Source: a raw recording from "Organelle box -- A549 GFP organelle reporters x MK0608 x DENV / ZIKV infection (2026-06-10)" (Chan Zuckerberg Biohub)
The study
Live A549 human lung adenocarcinoma cells, each well with one GFP organelle marker and one mCherry virus reporter, are imaged in 3D on a spinning-disk confocal, with or without dengue or Zika virus, in MK-0608 (an inhibitor of viral genome replication) or its solvent DMSO.

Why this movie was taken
It is one of 9 fields of well 01, uninfected with 30 µM MK-0608, a control to set beside uninfected DMSO and Zika-infected wells with either treatment. Top left: GFP-G3BP1, a stress granule marker (maximum projection, perhaps not the cells' whole depth). Top right: label-free phase, one plane. Bottom left: mCherry pAL17, a Zika translocation sensor; from general knowledge, such sensors are anchored in the endoplasmic reticulum and move into the nucleus once cut by the viral protease. Bottom right: merge, GFP green, mCherry magenta. Four frames, at 0, 6, 12 and 18 h after the first; 0.352 µm per pixel. Cells can move, divide or detach unseen between frames. Fluorescence is reduced in size, gamma 0.7, fixed contrast, and the brightest parts can saturate; bleaching, drift and focus are uncorrected. Fields of one well may overlap and are not independent replicates.

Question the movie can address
Without virus but with the drug, how are G3BP1 and the sensor distributed in the cells, and does this or the cell layer change over 18 h?

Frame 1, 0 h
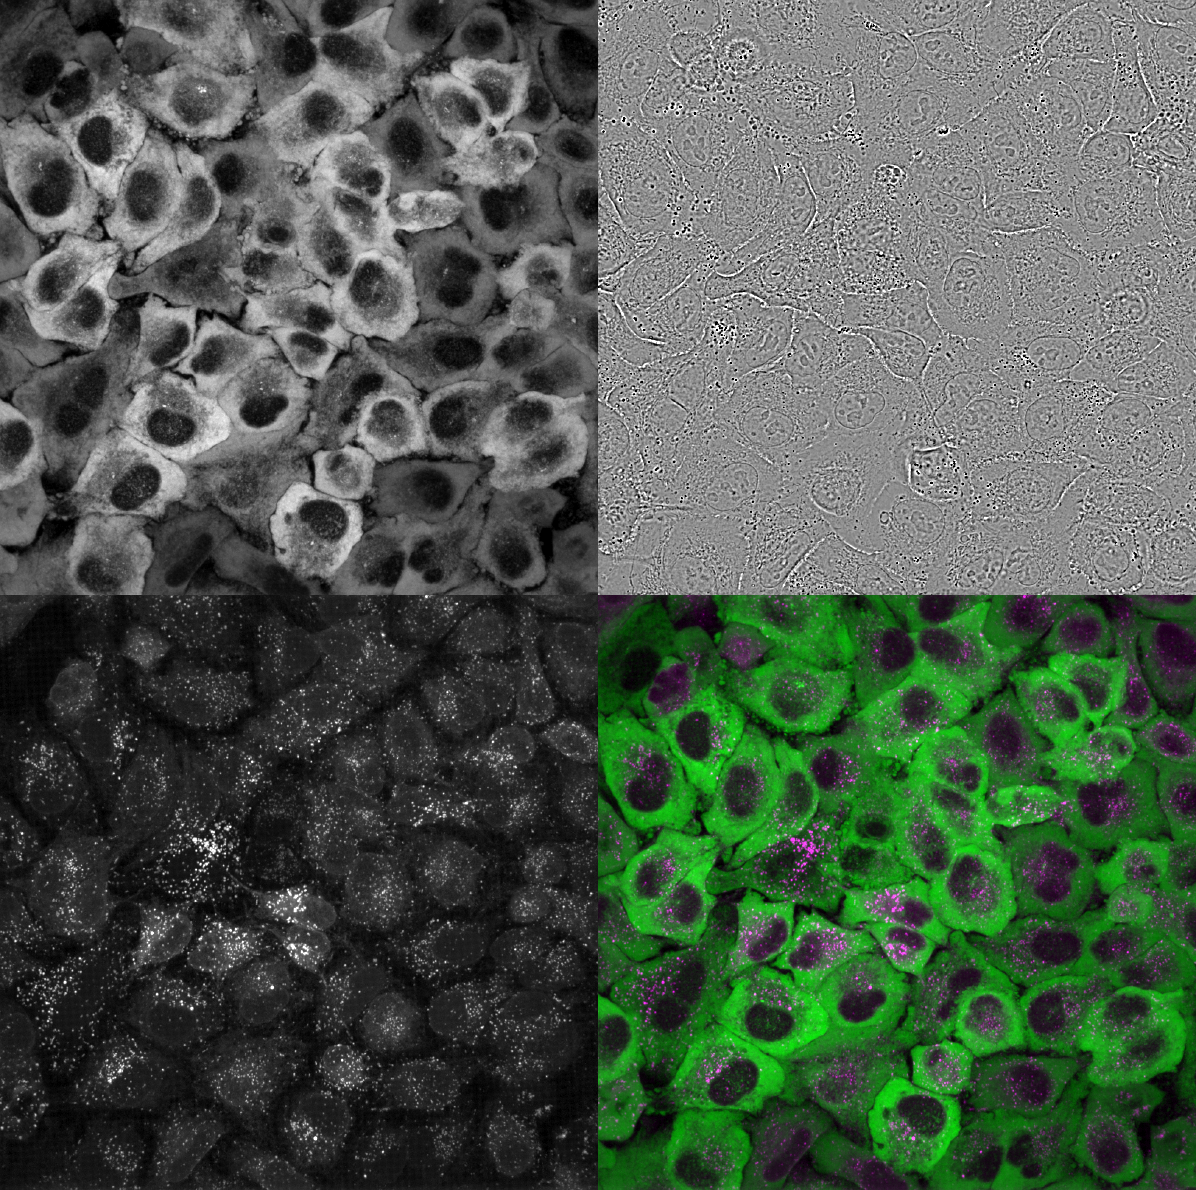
These A549 cells form a nearly confluent epithelial layer and carry two reporters of viral stress. G3BP1 is an RNA-binding protein that normally stays dispersed in the cytosol; when mRNA is released from polysomes as translation initiation stalls, it condenses with that RNA into stress granules (PMC10824102). The pAL17 sensor should stay tethered to the endoplasmic reticulum until the Zika protease cuts it and releases mCherry to the nucleus. With no virus present, this well tests whether MK-0608, which targets viral RNA synthesis, disturbs either reporter or the cells by itself.

At this point the cells look largely unstressed. G3BP1 fills the cytoplasm and is mostly excluded from nuclei, with only sparse small specks, gathered into one tight cluster beside the nucleus in a single cell, and no widespread large granules. Its level differs between neighbours, probably reflecting expression. The sensor lies mainly in cytoplasmic puncta, often beside the nucleus and strongest in a group of four narrow central cells. These may be lysosomes, where mCherry keeps fluorescing (PMC3931630), or aggregates. A weaker part outlines some nuclei, as ER-anchored protein in the nuclear envelope would. Many nuclei also carry a faint haze of sensor, no brighter than the cytoplasm around them, so weak nuclear signal here cannot mean viral cleavage; it may be free mCherry or out-of-focus light. Most cells are spread, with nucleoli visible by phase, and a few are rounded, either dividing or detaching.

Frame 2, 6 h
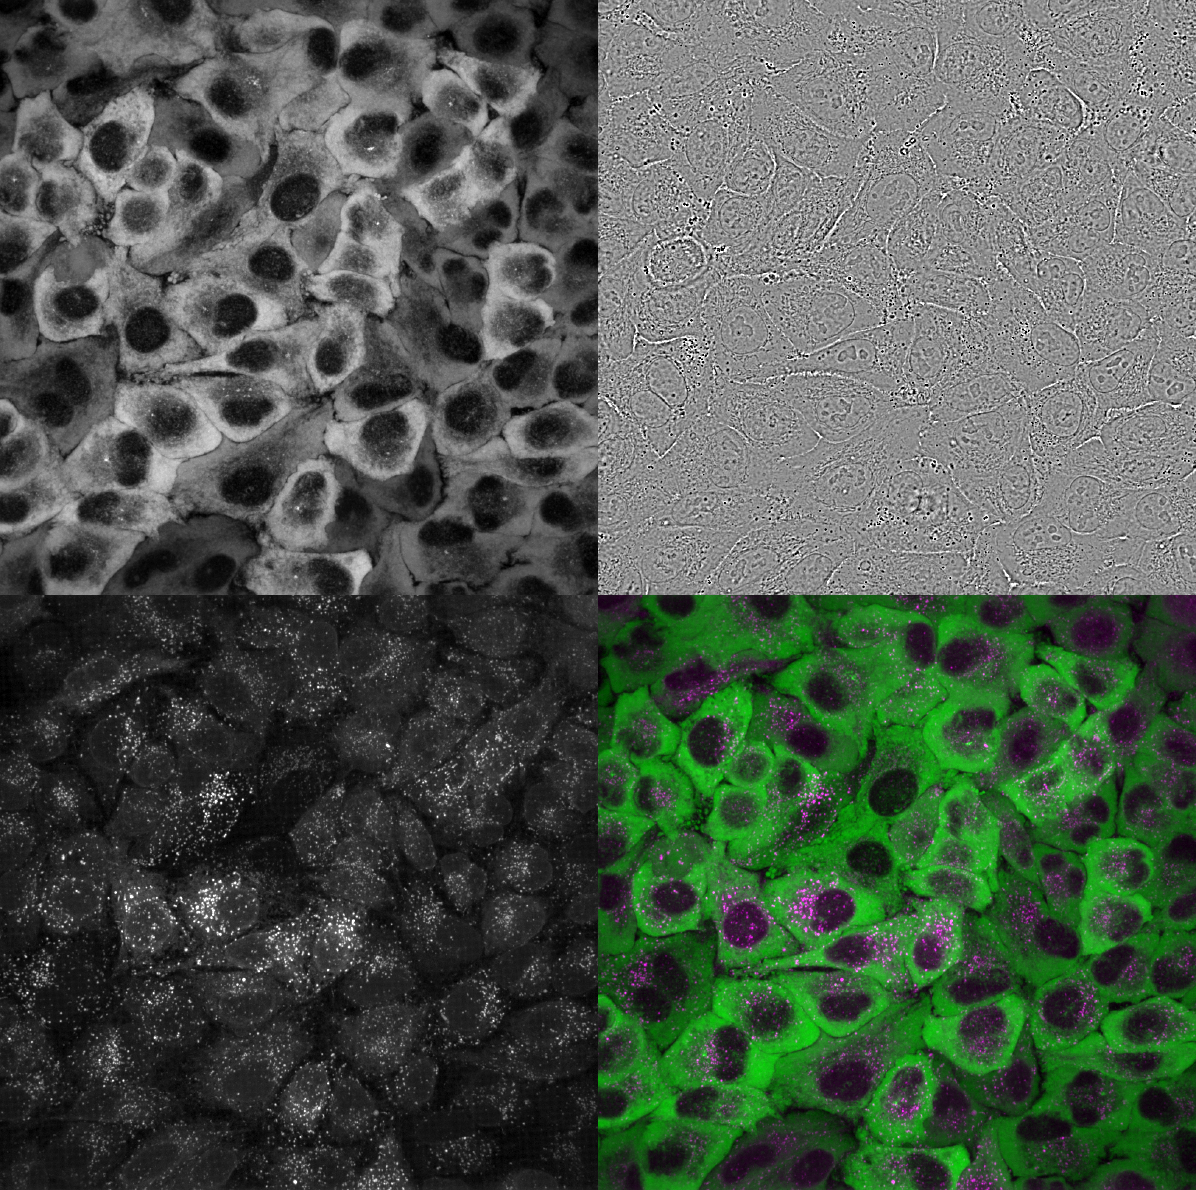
The layer stays alive under MK-0608 and spreads to close its spaces, and neither reporter shows a stress or cleavage response. Cell-free gaps shrink from about 3% to 1% of the field as cells flatten and crawl into them. Many cells have changed shape and neighbours, but the four central cells richest in sensor can still be recognised together: narrow and partly separated by gaps at 0 h, they have now spread, two of them into broad, flat cells and one with a long tail. One rounded cell at the left has G3BP1 throughout its body with no dark nucleus, which suggests mitosis, when the nuclear envelope breaks down and cytosolic proteins mix in. Three small cells now stand about where two larger ones lay and may include recent daughters, and a rough count of nuclei rises from about 70 to 80, but no division was caught.

G3BP1 remains dispersed in the cytoplasm with only isolated specks, so there is no sign of a widespread translation block. The speck cluster seen beside one nucleus is apparently still there in the same cell, so it is a lasting local feature rather than a spreading response. The sensor is still punctate and strongest in the same four cells, probably high expressers. Nuclei have not clearly gained signal, as expected without viral protease.

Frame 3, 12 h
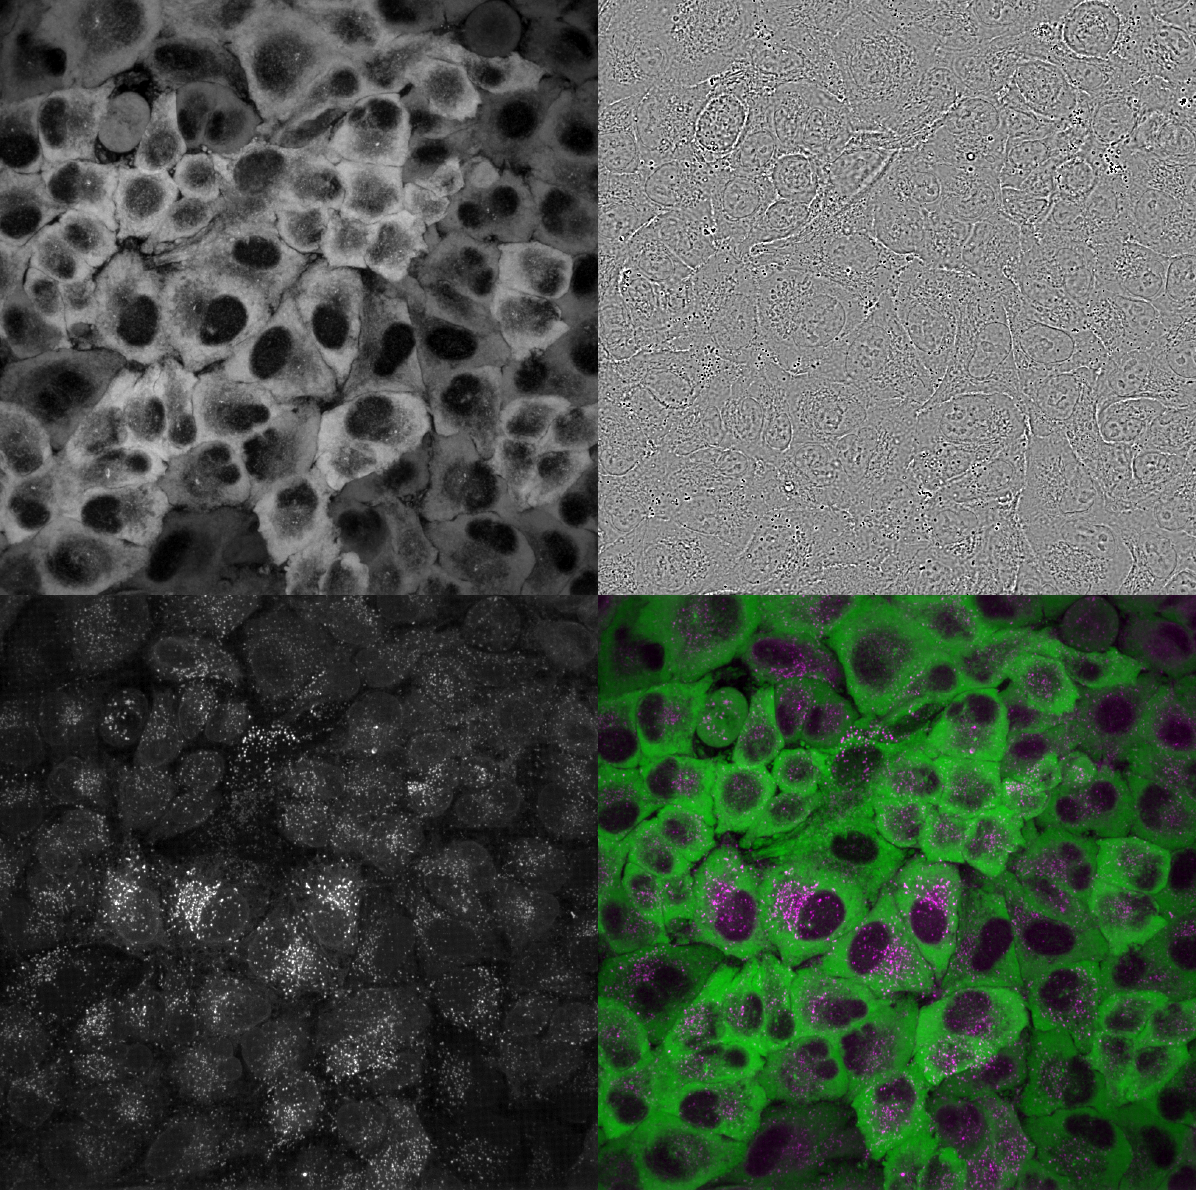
The layer keeps living and dividing under MK-0608, with no sign of a stress or cleavage response. The best evidence is in groups that stayed in place. At the right, a neighbouring pair of G3BP1-rich cells at 6 h has become a block of four smaller cells with similar G3BP1. Near the upper left, one G3BP1-poor cell appears to have become two, pressed together with a thin boundary between them. Two tight pairs now sit where the rounded cell of 6 h and its neighbour were. The divisions themselves fell between frames.

Two rounded cells toward the top have G3BP1 spread through the whole body with no dark nucleus. In the one beside a gap, sensor puncta surround a clear patch, as organelles do around condensed chromosomes, so mitosis is likely, although detachment is not excluded.

The four sensor-rich central cells are still together. Two large ones have stayed almost in place, while the elongated one has apparently pulled in its long tail and become compact. Their puncta remain gathered on one side of the nucleus, where lysosomes often cluster, and a faint rim and mesh around the nuclei fits a smaller ER-bound pool. Their nuclei hold only a faint haze, so there is no visible nuclear release. Across the field the puncta have lost about a fifth of their signal, through turnover, bleaching or focus. G3BP1 still shows only isolated specks, even in strong expressers.

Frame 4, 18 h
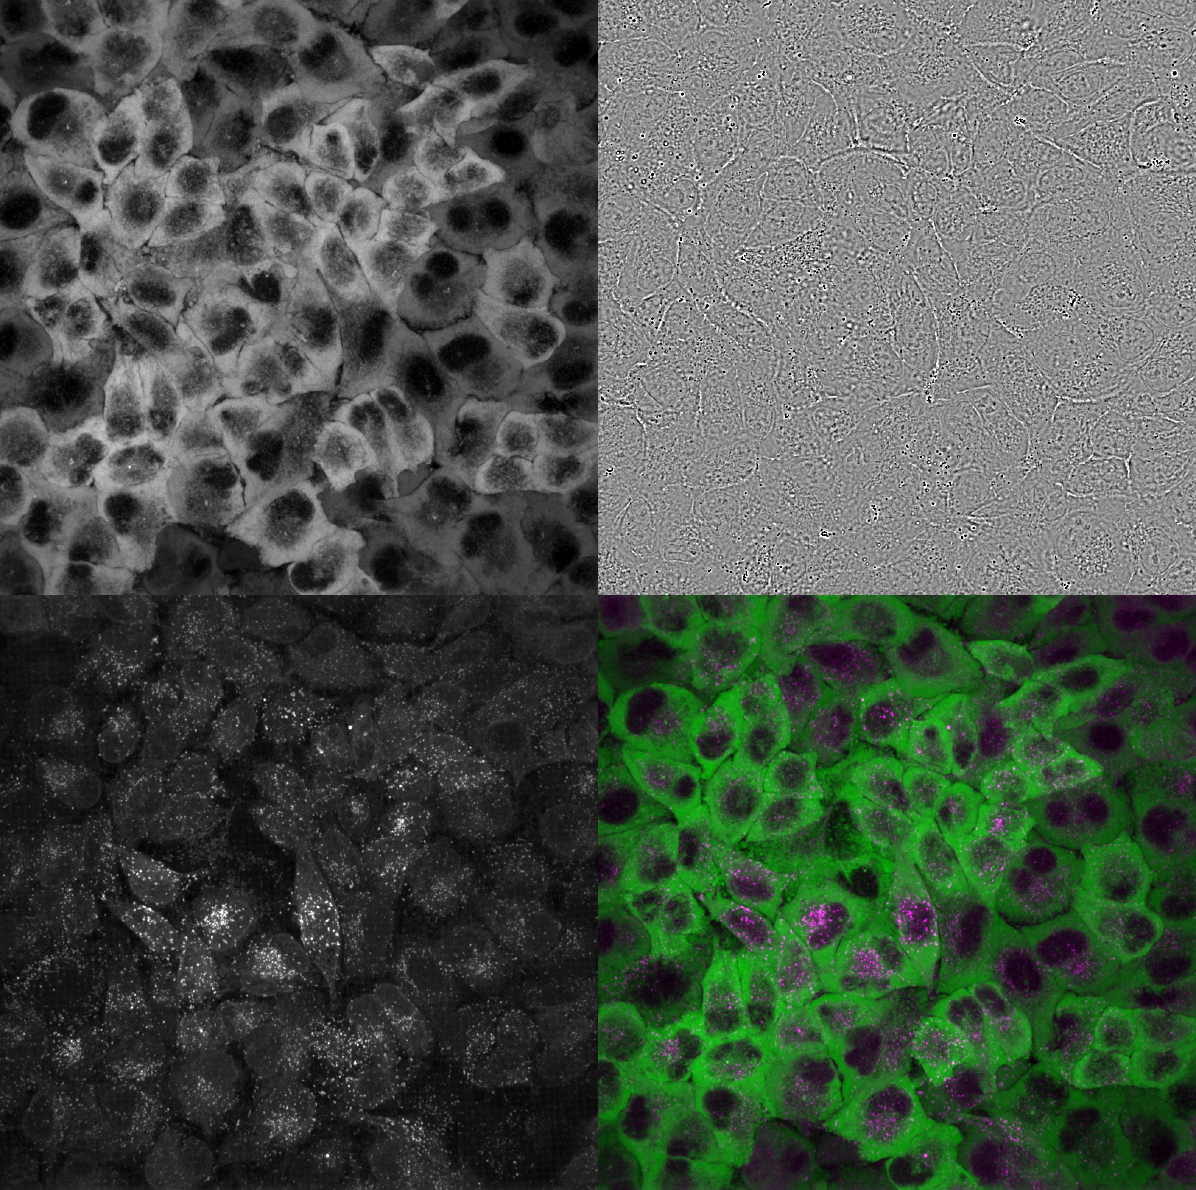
The layer becomes more tightly packed under MK-0608 without showing a stress response. Where four large sensor-rich cells lay at 12 h, about six sensor-rich cells now stand, several narrower and with smaller nuclei. Two parallel spindle-shaped cells with matching sensor replace the leftmost of the four, so division of some of them is the likeliest reason, although the divisions fell between frames and lateral squeezing probably adds to it. Where the rounded cell beside a gap and one neighbour sat, three nuclei now lie close together, which favours mitosis over detachment. The block of four G3BP1-rich cells at the right is still together.

G3BP1 still fills the cytoplasm with only isolated specks, so crowding has not triggered widespread condensation. Many nuclei look less sharply dark, probably because compact cells are taller and the projection lays cytoplasm over them. The spindle-shaped central cells show more diffuse sensor besides puncta, perhaps because they are thicker; the puncta of the whole field have again faded by about a fifth while the haze is steady. No nucleus clearly stands out, and nuclear sensor is still about level with the cytoplasm, so cleavage is not indicated. Over 18 h the drug causes no obvious toxicity here: a rough count of nuclei rises by about a third, from 70 to 90, within the range of two DMSO fields counted the same way.

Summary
Uninfected A549 cells under MK-0608 keep a living, moving, dividing layer and carry two idle reporters. G3BP1 stays dispersed in the cytosol and would condense with untranslated mRNA if translation initiation stalled; the sensor should release mCherry to nuclei only if viral protease cut it. At 0 h, G3BP1 fills the cytoplasm around dark nuclei, with isolated specks, while the sensor lies mainly in puncta, with a faint nuclear rim and haze. By 6 h the cells have spread and closed most gaps, and one rounded cell without a dark nucleus is probably mitotic. By 12 h a G3BP1-rich pair has become four small cells and a G3BP1-poor cell two, so cells are very likely dividing. Four sensor-rich central cells can be followed from 0 to 12 h; by 18 h about six smaller ones stand in their place, probably including daughters. Mean G3BP1 signal falls about 18%, mostly by 12 h, and sensor puncta fade about 40%, mostly after 6 h, perhaps through bleaching, dilution or focus. Neither reporter shows a clear stress or cleavage response.

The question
Largely yes. All four frames show cytoplasmic G3BP1 without widespread granules, and a punctate, uneven sensor without nuclear accumulation (nuclear signal about 0.9 of the cytoplasm throughout). The same measures do respond in a Zika-infected DMSO field, where strong G3BP1 granules multiply about fourfold and nuclear sensor rises from about 0.9 to 2.6 times the cytoplasm, so the quiet result here is informative. The layer does change: gaps close by 6 h and a rough nuclear count rises by about a third over 18 h. Three fields of this well gain 30 to 60% and two uninfected DMSO fields 30 to 65%, so no slowing of growth is evident. Mean G3BP1 signal falls about 18% in all three drug fields but 3 to 11% in the DMSO fields; one well each, with gaps filling at different rates, cannot show a drug effect. Sensor puncta fade in both. Six-hour gaps could miss brief stress granules.

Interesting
1. The sensor is mainly punctate in all frames, with only a faint nuclear rim and mesh that look like ER. The puncta could be lysosomes, where mCherry stays fluorescent (PMC3931630), or aggregates that reduce the sensor available to protease. Nuclear release in the infected field shows that enough cleavable sensor remains. The identity of the puncta is unknown; lysosome and ER dyes, and bafilomycin treatment, would test it.

2. Two neighbouring G3BP1-poor cells at the right have a lobed or double nucleus at 0 h and two distinct nuclei within one outline at 6, 12 and 18 h. They probably stayed binucleate throughout, so any failed cytokinesis may predate filming; A549 aneuploidy is another source. I am moderately sure, since overlapping cells can mimic it. Membrane and DNA labels with frequent imaging, in drug and DMSO, would decide.

3. Small cells form cohesive groups with similar G3BP1 levels. One block of four arose where a matching pair stood 6 h earlier and was still together at 18 h, which favours clones inheriting reporter level over cells sorted by crowding, at least there. Lineage tracking every 10 minutes, or sparse barcoding, would test how general this is.

